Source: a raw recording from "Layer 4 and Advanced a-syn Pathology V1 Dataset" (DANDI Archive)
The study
Alpha-synuclein preformed fibrils, which seed Lewy-like aggregates, were injected into mouse primary visual cortex (V1). Neuronal calcium was then imaged in vivo to follow activity in layer 4 (other mice, 3-6 months later) and at an advanced stage of pathology (Thy1-jRGECO1a mice, 11-13 months).

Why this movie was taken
It is a spontaneous activity run in V1 of live Thy1-jRGECO1a mouse 1166, 11 months after injection; the file does not say whether fibrils or control. Two-photon imaging of jRGECO1a, a red calcium indicator in excitatory neurons, brighter when they fire; aggregates are not labelled. Left: fluorescence, fixed contrast. Right: same field, dF/F above each pixel's 30th percentile in this clip, 0% (black) to +52% (white); fine speckle is noise, embossed edges are tissue motion. The clip covers 59.6 s in 150 frames, 0.4 s apart, each averaging 4 raw frames (618-1217 of 3000, 10 Hz), so brief events are blurred. Frames were rigidly aligned (shifts up to 4 px) and smoothed in time and space; bleaching is uncorrected. Scale and depth are not given; the view may be rotated or mirrored.

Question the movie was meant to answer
What spontaneous calcium activity, if any, occurs in this field, where and when, and can it be told from noise and motion?

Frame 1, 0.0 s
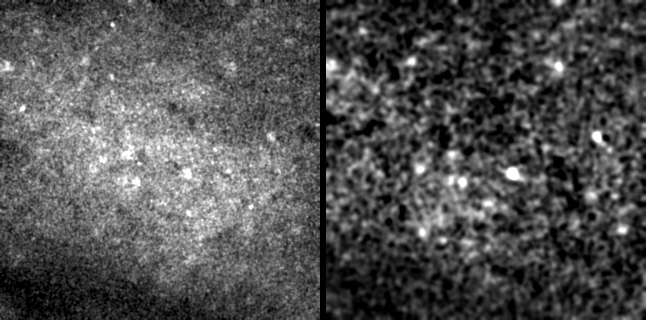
This is excitatory circuitry in the visual cortex of a living mouse. Pyramidal neurons expressing jRGECO1a sit in a mesh of dendrites and axons, while inhibitory cells, glia and any aggregates are unlabelled. When a neuron spikes, voltage-gated channels admit calcium and the indicator brightens; in Thy1-jRGECO1a mice the signal then halves within about 0.1-0.2 s (PMC6181368), so a brief burst should last only a frame or two here. Without a stimulus, firing reflects recurrent, thalamic and arousal-related input. In somatosensory cortex, alpha-synuclein fibrils raised spontaneous activity and synchrony (PMC8643497), but this animal's treatment is unknown, so one clip cannot test that effect.

The clip opens with the whole field raised, the neuropil standing about 14% above its baseline. That could be activity shared across many processes, a different depth, or early brightness. Above this, a few compact sites, probably small somata or thick processes, stand out further; the strongest lies mid-field, with a smaller cluster beside it, and several coincide with bright structures in the raw fluorescence. Other bright puncta show no matching rise, so they are probably jRGECO1a stored in lysosomes, which answers poorly to calcium (PMC4846379), or autofluorescent lipofuscin. Only decay and recurrence can separate calcium from motion or early brightness.

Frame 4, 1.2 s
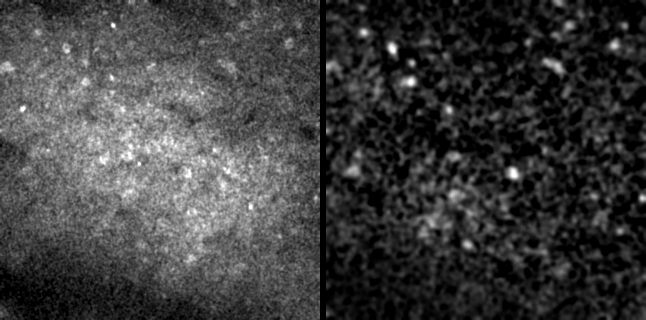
A shared rise in the circuit is subsiding by 1.2 s while different neurons come to dominate, although the brain is probably also shifting in depth. Neuropil stays near 12-13% above baseline to 0.4 s and about 11% at 0.8 s, then halves to about 6% at 1.2 s. Two sites in the upper left rise in sequence against this fall, one by 0.4 s and its neighbour by 0.8 s, and both stay raised. In the raw fluorescence they are small rings, as expected of somata with jRGECO1a in the cytoplasm and little in the nucleus. Meanwhile the site toward the right edge fades stepwise and is gone by 1.2 s, as does part of the central cluster, which suits calcium clearance.

The mid-field cell stays raised throughout but changes from a solid spot to a fainter ring, and a dark patch sharpens at the left edge, which firing cannot explain. Small axial movement, from breathing or locomotion for instance, would swap structures in and out of focus, and rigid alignment cannot correct it. Shared activity and movement therefore probably overlap here, and neither alone accounts for both the field-wide fall and the cell-by-cell differences.

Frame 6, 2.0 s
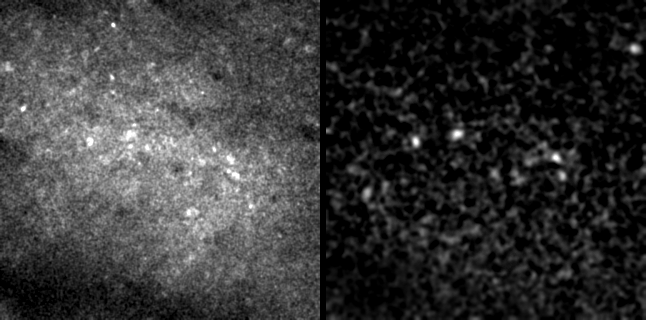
A field-wide rise in the circuit ends here as the imaged slice of cortex probably shifts in depth, so firing and focus change together. Neuropil falls from about 11% above baseline at 0.8 s to baseline at 1.6 s, and the upper-left ring-shaped somata and the diffuse patch below mid-field fade with it. The mid-field cell loses about half its excess. By 2.0 s a new group stands out: two compact cells left of centre, a close pair right of centre and one near the right edge.

Thy1-jRGECO1a signals halve in about 0.1-0.2 s (PMC6181368), so losing several cells within one 0.4 s step is compatible with calcium clearance after shared activity ends and does not by itself show refocusing. However, dark holes, probably unlabelled cells or vessels cut across, open at mid-field and above it, and the fine structure no longer matches the opening seconds, which calcium cannot produce. The brightest stable puncta stay in place, so the tissue has hardly moved sideways.

Some of the new cells may also be firing, but a single frame cannot show it.

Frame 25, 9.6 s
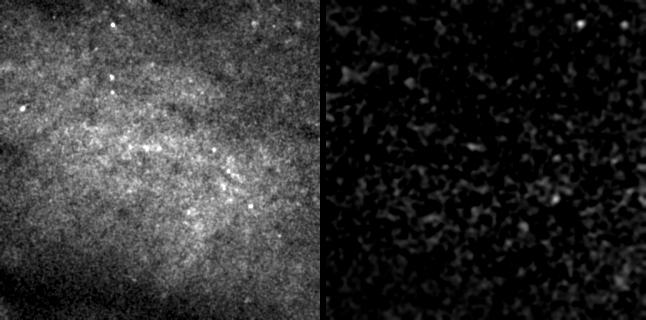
A modest field-wide rise passes through the circuit before different neurons take turns above baseline and the field quiets by 9.6 s. Neuropil climbs from about 1% at 2.0 s to about 7% at 2.8 s and sinks back by 5.2 s, probably as many processes become active together, although a depth change could contribute. The two cells left of centre have dropped by 3.2 s, yet the upper cell of the right-hand pair stays raised through 6.0 s. A single uniform depth shift does not easily explain that mismatch, so some independent firing is plausible.

An upper-left cell is raised from 2.8 to 6.8 s, dipping near 4.0 s and strengthening again by 5.2 s, then a neighbour takes over from 7.2 to 8.8 s. Because Thy1-jRGECO1a clears quickly, signals this long need repeated spiking, or somata resting in focus. A small upper-right site stays raised from 5.2 s onward, without the decay expected of one brief burst.

Dark holes present at 2.0 s have weakened by 9.6 s, so depth is still changing. The final quiet, with neuropil slightly below baseline, probably combines less firing with tissue returning near its baseline plane.

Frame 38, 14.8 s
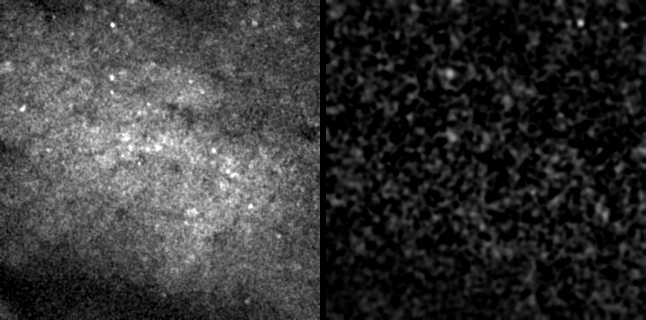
The circuit is at its quietest, with scattered weak rises in single cells, and begins to brighten as a whole only at the end. A mid-field neuron or process strengthens between 9.6 and 10.4 s, dips by 11.2 s, partly recovers at 11.6-12.0 s and is lost by about 12.8 s. The rise is modest, about 30% at its peak, on a structure that was already bright. Two short spike bursts could give that double course, as could small focus changes, so it is weak evidence for firing.

Three sites roughly in a line are raised together at 13.2 s and gone by 14.0 s. Their starts are staggered, the lowest beginning by 12.4 s and the uppermost two later, which suits separate firing or uneven tissue movement better than one shared event. A small upper-right site fades to half by 10.8 s and recovers gradually over 11.6-13.2 s, so it was not steadily raised.

Neuropil reaches about 3% below baseline at 13.6 s, then climbs to about 2% above it at 14.8 s, when an upper-central cell is also raised. Such a coherent lift is more than random speckle; it could be the onset of shared input or of a depth shift.

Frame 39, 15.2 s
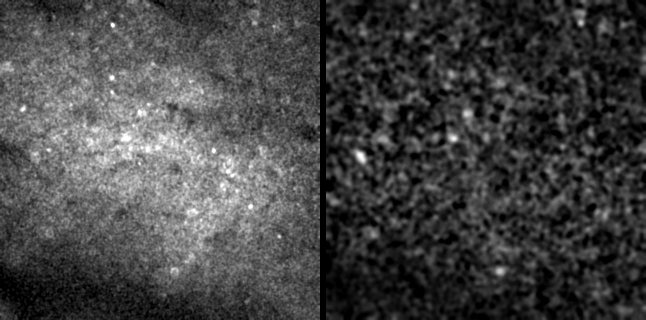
A field-wide rise sweeps the circuit, probably shared neuropil calcium, at the same moment as the imaged plane shifts. Neuropil jumps from about 2% to 9% above baseline within one 0.4 s step, across the left, middle and right of the field and in bright and dim tissue alike. With it, jRGECO1a signal rises in a cell near the left edge, two cells left of centre and one low in the field, while the upper-central cell lit at 14.8 s weakens. That loss is not too quick for this mouse line, whose signal halves in about 0.1-0.2 s (PMC6181368).

In other work on mouse visual cortex, neuropil activity is coherent over hundreds of micrometres and much more so than activity between cells (PMC5519560), so shared input with only a few strongly active somata would be unsurprising. Some of the new somata have nevertheless also come into focus: the low cell was almost invisible at 14.4 s and now appears as a ring, as somata do when the plane cuts through their unlabelled nuclei. Stable puncta barely move sideways, so the shift is mainly axial. The left-edge site is the strongest and could be a transient, but its decay has yet to be seen.

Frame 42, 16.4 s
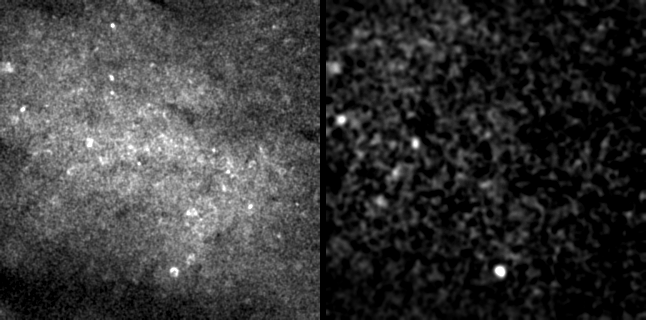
A brief shared rise peaks and passes, and one pyramidal neuron low in the field goes on signalling after it. Neuropil peaks about 12% above baseline at 15.6 s and is down to about 3% by 16.4 s. The low cell's jRGECO1a signal climbs from about 40% at 15.2 s to nearly 100% at 16.0 s and is still near 90% at 16.4 s. Its soma was already a ring at 15.2 s and keeps much the same size as it brightens. That suits calcium rising in a cell already in the plane, and because the indicator clears fast, lasting signal implies continued spiking. Refocusing remains possible until its decay is seen.

The left-edge site rises and falls with the neuropil, strongest at 15.6 s, weaker at 16.0 s and nearly lost by 16.4 s. That graded course fits a brief transient in a cell recruited by the same event. The two cells left of centre also fade by 16.4 s, as a different cell between them appears abruptly at 15.6 s and others emerge farther left. Neuropil is weakest on the right, through uneven activity or tissue tilt, so depth change still confuses which of these newcomers are firing.

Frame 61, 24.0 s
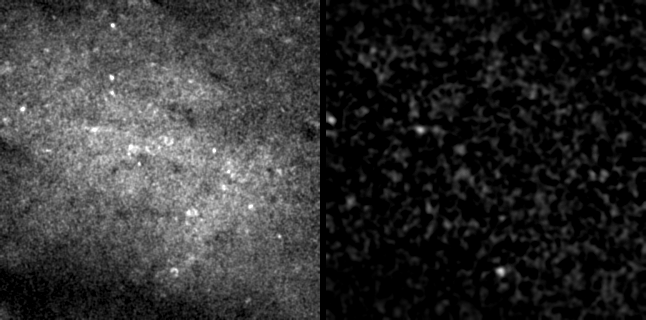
The low-field neuron probably fires in two bouts, though drift in depth may add to their contrast. Its jRGECO1a signal stays high through 18.0 s, falls over the next 0.8 s to about 20%, hovers at 17-36% with a dim ring still visible, then climbs to about 80% at 22.8-23.2 s and is back near 45% at 24.0 s. The soma never disappears completely between bouts, and a ring-like soma just above it shows no matching rise, which favours calcium. The outline does dim greatly and looks like an open ring at 24.0 s, so refocusing could contribute.

The cell left of centre holds its signal through 18.0 s and is gone by 18.8 s, over the same steps as the low cell. Several neighbours falling silent together would look like this, as would a shared movement.

Neuropil rises weakly across the field, to about 6% at 19.6 s and 5% at 21.2 s, with scattered cells raised near 20.0 and again at 22.8 s. This is a modest shared rise, smaller than the one near 15.6 s. By 24.0 s an elongated process, probably a dendrite, stands out left of centre while dark holes reopen mid-field, suggesting a depth shift.

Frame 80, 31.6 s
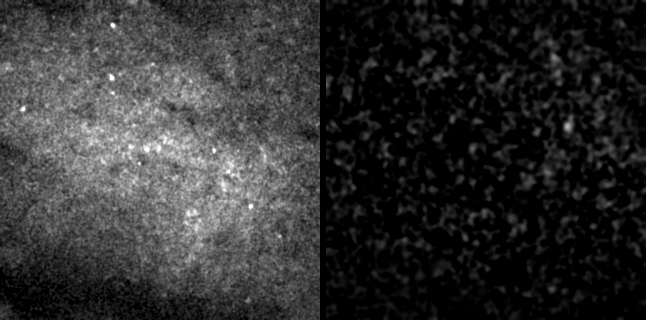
One neuron just below mid-field gives a graded, transient-like rise during a weak shared rise of the neuropil. Its jRGECO1a signal is still absent at 28.0 s, grows at 28.4 and 28.8 s, peaks around 29.2-29.6 s, when a compact soma stands out in the raw fluorescence, and is nearly gone by 30.4 s. Neuropil climbs to about 5% from 28.8 s and stays there through 30.0 s. A short spike train within shared activity would produce this, and the fine structure of the background changes little meanwhile, so refocusing is the weaker reading, though not excluded. Another cell to its right becomes clear only at 30.4 s and is strongest at 30.8 s. That staggered order suits separate firing within the wider rise.

The low-field neuron loses most of its signal by 25.2 s while its ring-shaped soma remains visible through 26.4 s, modestly strengthening the case for calcium clearance. By 31.6 s the ring itself is lost, so focus also changes.

Activity is sparse again at 31.6 s, with neuropil at baseline and one weak site toward the right. The earlier elongated process has not persisted, leaving its calcium signal unconfirmed.

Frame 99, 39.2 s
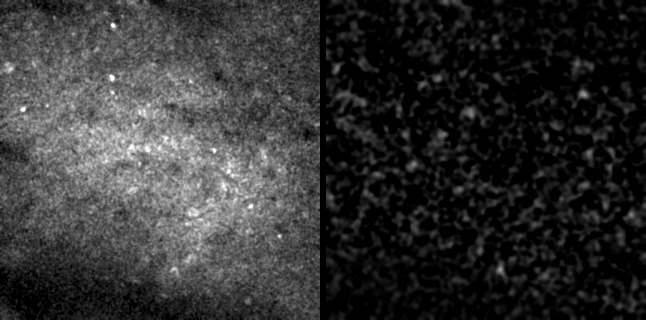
A brief shared rise crosses the circuit at 35.6 s, and the low-field neuron signals after it. Neuropil climbs from about 2% below baseline at 34.8 s to about 5% above at 35.6 s and is back by 36.8 s, with the fine structure little changed, so synchronous input is plausible. The low-field neuron, modestly raised at 32.4-32.8 s and lost by 33.6 s, begins rising at 35.6 s, holds about 50-60% from 36.0 to 38.0 s and declines step by step to about 27% at 39.2 s. Its ring stays visible through that decline, which suits spiking that tapers off.

Two right-side cells are raised over the same seconds but on different schedules. The outer one peaks at 36.8 s and has dropped by 38.0 s; the inner one peaks near 38.0 s, when a thin process, probably a dendrite, brightens with its soma. Back-propagating spikes would carry calcium into a dendrite, although a plane that cuts along it would look similar. Those differing times are hard to explain by one depth shift.

Other cells turn over faster: one near the top right and one left of centre stand out at 34.0 s and fade by 35.2 s, and an upper-left ring-shaped soma is raised from 37.2 to 38.0 s. The field is nearly quiet at 39.2 s.

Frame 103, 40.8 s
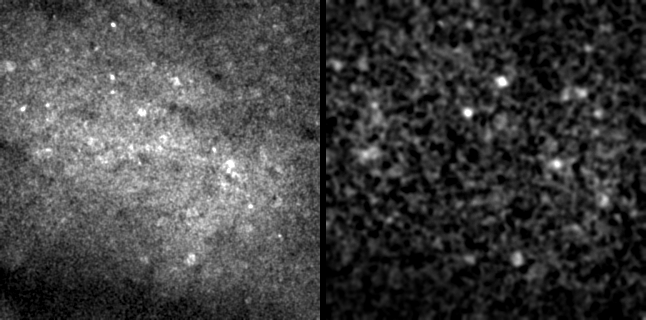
A shared rise begins after a quiet stretch and several pyramidal neurons brighten with it, probably a short population event with some movement mixed in. Neuropil goes from about 1% above baseline at 40.0 s to 5% at 40.4 s and 8% at 40.8 s across the whole field. A compact upper-central soma, only faintly raised before, strengthens at 40.4 s and is strong at 40.8 s, while its upper-right neighbour goes from weak to strong. A cell right of centre stands out only at 40.8 s. This stagger could reflect successive spiking, and the first and third sites already had some structure in the raw fluorescence, which favours jRGECO1a brightening in place.

The familiar low-field neuron's signal had already dwindled gradually, from about a quarter above baseline at 39.2 s to almost nothing by 40.0 s, before a separate soma up and to its right becomes distinct. That neighbour was already faintly visible, so its brightening is not simply an exchange of planes. Some axial movement is still likely, because several background structures change at the same time, and synchronous firing and movement often go together when an animal becomes active. Decay in these cells with their outlines still visible would strengthen the case for firing.

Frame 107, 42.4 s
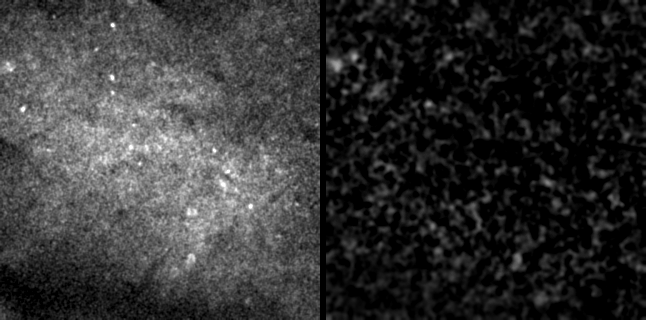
One low-field pyramidal neuron now gives the clip's best case for spiking, during a shared rise that is ending. This soma, just up and to the right of the familiar low-field cell, is about 34% raised at 40.8 s, 62% at 41.2 s, highest at 70% at 41.6 s and 60% at 42.0 s. Its outline stays in place throughout, and at 42.4 s it remains visible as a soma although little dF/F is left. A short spike train, loading the cytoplasm with calcium that is then cleared, fits this well. The drop within the last 0.4 s matches the fast clearance measured for jRGECO1a in Thy1 mice (PMC6181368), so movement is not needed to explain it.

Neuropil stays about 7% above baseline to 41.6 s and returns to it by 42.4 s, so this cell's peak falls late in a shared event. The upper-central pair also decays: the lower-left cell is weakening from 41.2 s, and its partner stays strong until 41.2 s, is weaker at 41.6 s and nearly lost at 42.0 s. Both outlines fade with the signal, so refocusing remains possible for them. The near-quiet at 42.4 s therefore looks mainly like the end of a population event, with some movement added.

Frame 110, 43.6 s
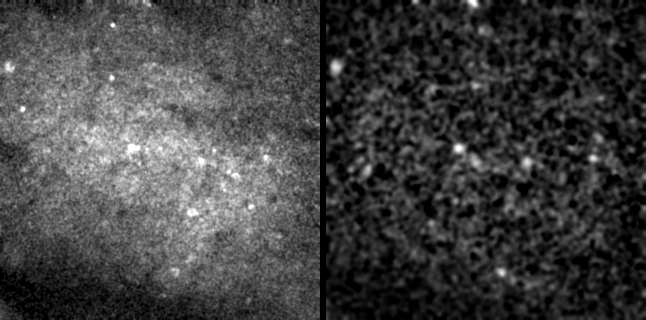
Another shared rise starts within about a second of the last, and a new set of neurons stands out with it. Neuropil is near baseline at 42.4 s, then reaches about 6% at 43.2 s and 7.5% at 43.6 s. By 43.2 s a cell left of centre is strongly raised and another right of centre moderately so. Both persist at 43.6 s, when a right-side site and the familiar low-field neuron also stand out. Shared input that recruits some somata more than others would give this pattern, as could a plane with more labelled processes.

Focus has probably changed too, because the low-field ring sharpens from faint to clear, a small upper-left punctum vanishes and the fine structure departs further from the clip's usual pattern than in most earlier bouts. The ring-shaped soma up and to its right has dimmed but does not vanish, and its jRGECO1a signal fell before its outline weakened, so its transient at 41.6 s still looks like calcium.

The left-of-centre cell keeps its place and could be firing, but its decay has not been seen.

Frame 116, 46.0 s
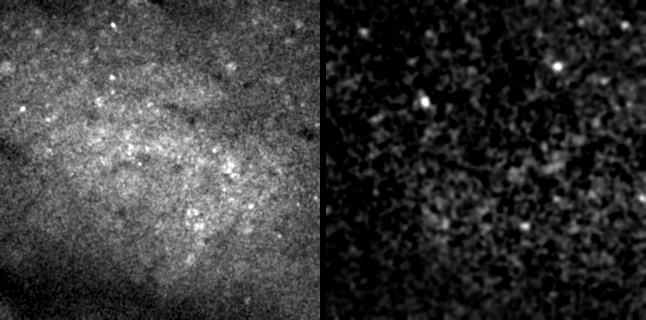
The circuit reaches its largest shared rise since 15.6 s, and several pyramidal neurons are raised within it while the imaged plane also drifts. Neuropil climbs from about 7.5% at 43.6 s to nearly 10% at 44.4-44.8 s, then falls to about 3% by 45.6-46.0 s. The left-of-centre cell weakens at 44.0 s and loses its jRGECO1a signal by 44.8 s while structure there remains bright, as calcium clearance would produce. A cell of the right-hand pair rises at 44.0 s, peaks around 44.4 s, stays strong at 44.8 s and is weak at 45.2 s. That graded course suits a short burst of spikes.

Two other sites, one of them the mid-field cell that led the clip's opening, begin rising at 44.4 s, peak at 44.8 s with the neuropil and fade over the next two steps. Their return could mean that the same cells fire in both events, or that the tissue has returned to the opening depth. Refocusing clearly contributes, because dark holes open mid-field, a solid structure low in the field breaks into a ring-like group and the fine structure differs most here from the rest of the clip. A cell above and left of centre appears abruptly at 44.4 s and stays raised through 46.0 s; sustained firing or refocusing could explain it.

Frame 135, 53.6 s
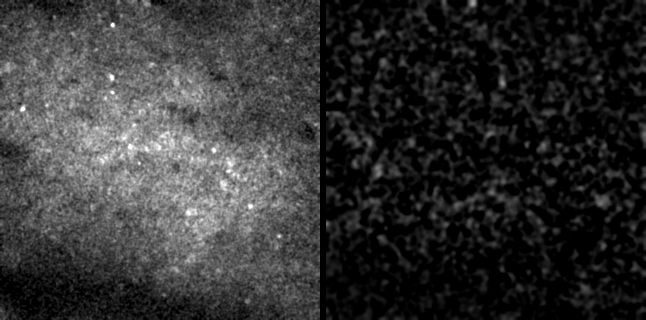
Spontaneous activity becomes sparse again after a weak neuropil rise of about 4% at 46.8 s. A ring-shaped soma low in the field, probably the familiar low-field neuron, gives modestly better evidence of repeated firing before the circuit goes quiet. Its jRGECO1a signal is raised at 47.2 and 48.4 s, about 40% at 49.6 s, then strong again near 60% at 51.2 s. Its ring stays visible through the dip, so calcium clearance followed by another short spike train fits better than complete loss of focus. Over 51.6-52.4 s signal and ring fade together, so that final drop may include a depth shift.

The two cells raised across the upper field at 46.0 s are lost by 47.2 s as others stand out. Of these, a mid-field cell falls by 48.4 s although structure remains there, which suits clearance; an upper-central cell lasts through 48.4 s. At 52.0-52.8 s a cell just up and to the left of that mid-field cell flares and is gone by 53.6 s, with no field-wide change. A brief burst is a good fit, though refocusing is possible. Neuropil remains near baseline after 48.4 s, so these last events belong to single cells rather than to a shared rise.

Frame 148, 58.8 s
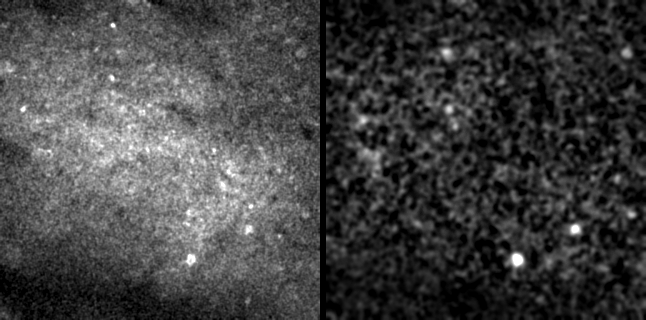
Single-cell transients come first, then another shared rise with a repeat transient in a low-field neuron. After the quiet at 53.6 s, one upper-central neuron's jRGECO1a signal is strong at 54.4-54.8 s, weaker at 55.2 s and gone by 56.0 s, with neuropil at baseline. That graded fall suits calcium clearance after a short spike train. The soma itself also fades from the raw fluorescence, so drift is not excluded, but the same cell brightened during the shared rise near 40.8 s. A small upper-right cell strengthens from 56.0 s, peaks at 56.8 s and is lost by 58.0 s.

Neuropil then climbs to about 3% at 58.0 s, 6% at 58.4 s and 8% at 58.8 s. The soma that flares with it is the neighbour just up and to the right of the familiar low-field neuron, the one that peaked at 41.6 s; it goes from about 6% to 47% and 63% over the same steps, with a second cell farther up and to its right. The familiar ring-shaped neuron stays at baseline and dim. A second in-place rise of one soma during a second shared event strengthens the case for firing. Some puncta dim and a ring-shaped soma above changes form, so movement probably accompanies it.

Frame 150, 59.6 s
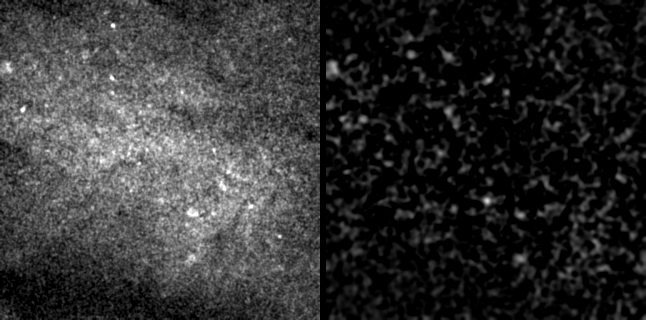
The shared rise ends as the clip closes, and the two flaring low-field neurons lose their raised signals with it. The right-hand cell is already weaker at 59.2 s, while the other, the soma up and to the right of the familiar low-field neuron, stays near 50% until then and is under 20% by 59.6 s. Different decay times suit separate firing, and the soma remains faintly visible after its signal has gone. Loss within 0.4 s is compatible with Thy1-jRGECO1a clearance (PMC6181368). The soma above becomes compact again without a rise in dF/F and a dimmed punctum at lower right returns, so the tissue is probably settling as well. Neuropil falls from about 8% to below baseline over two steps.

Over the minute, the circuit shows repeated brief field-wide rises of about 5-14%, each recruiting a few somata, separated by quiet spells with scattered single-cell transients. These rises probably include synchronous neuropil calcium, with axial motion added in several. The neighbour soma's two events at 41.6 and 58.8 s, the low-field neuron's repeated rises and a few graded events elsewhere are the best evidence for spiking. None is proven, and the clip cannot show whether pathology alters firing.

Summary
Excitatory neurons in V1 fire without a stimulus through recurrent, thalamic and arousal-related input. Each spike admits calcium, which brightens jRGECO1a for a fraction of a second; in Thy1-jRGECO1a lines the signal halves in about 0.1-0.2 s (PMC6181368). Here the circuit shows repeated shared rises of the neuropil across the whole field, each about one to three seconds long: about 14% as the clip opens, 7% at 2.8 s, 12% at 15.6 s, 6% at 19.6 s, 5% at 29-30 s and 35.6 s, 8% at 40.8 s, 10% at 44.8 s and 8% at 58.8 s. Quiet spells lie between them (9.6, 31.6, 42.4, 53.6 s).

Scattered somata rise within or between these events. The low-field neuron, hardly visible before 15.2 s, is raised repeatedly (15.6-18.0, 22.4-24.0, 36.0-38.4, 47.2-51.6 s). Its neighbour up and to the right flares twice, peaking at 41.6 and 58.8 s. One of a right-hand pair rises and falls at 44.0-45.2 s, and an upper-central cell fades over 54.8-56.0 s.

The tissue also moves in depth. Somata swap in and out and dark gaps open or fade, notably around 1.6-2.0, 15.2 and 43-46 s, so part of the turnover between cells is refocusing.

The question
The movie answers this partly. It shows two kinds of candidate activity: field-wide neuropil rises and compact rises in a few somata. The shared rises exceed speckle, because they are coherent across the field and appear in bright and dim tissue alike. The contrast of stable puncta does not scale with them, so a change in illumination is unlikely. At 15.6, 29 and 35.6 s the fine structure changes little more than in quiet stretches, and similar 3-7% rises occur in another mouse whose recording needed shifts of at most 1 px. Synchronous neuropil calcium is therefore the likelier reading, although at 0-1 and 43-45 s focus clearly changes too.

For single cells, the best evidence is the neighbour soma at 41.6 s, which brightens in place, falls and remains visible, and repeats at 58.8 s; and the low-field neuron at 47.2-51.6 s, whose ring stays visible while its signal dips and returns. The graded events at 28.4-30.4 and 44.0-45.2 s support them. No event is proven to be spiking, and an effect of pathology cannot be judged.

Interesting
First, the neuropil rises as a whole while only a few somata are strongly raised. In other work, neuropil activity in mouse V1 is coherent over at least 200 micrometres and far more so than activity between cells (PMC5519560). I have moderate confidence that it is calcium. Simultaneous pupil, running and field-potential recordings, with a calcium-insensitive label in the same cells, would test it.

Second, shared rises and axial shifts sometimes coincide. Both could accompany locomotion, grooming or arousal. I am fairly sure some axial motion occurs, but its cause is a guess. Fast volumetric imaging would separate the two, and a group comparison could ask whether the rises are larger after fibrils, since fibril-seeded somatosensory cortex showed more spontaneous activity and synchrony (PMC8643497).

Third, several small puncta hold their place with little matching dF/F. They are probably jRGECO1a stored in lysosomes, which is known in V1 neurons and answers poorly to calcium (PMC4846379), though lipofuscin is possible. Emission spectra, then histology for lysosomes and phosphorylated alpha-synuclein in fibril and control mice, would help.

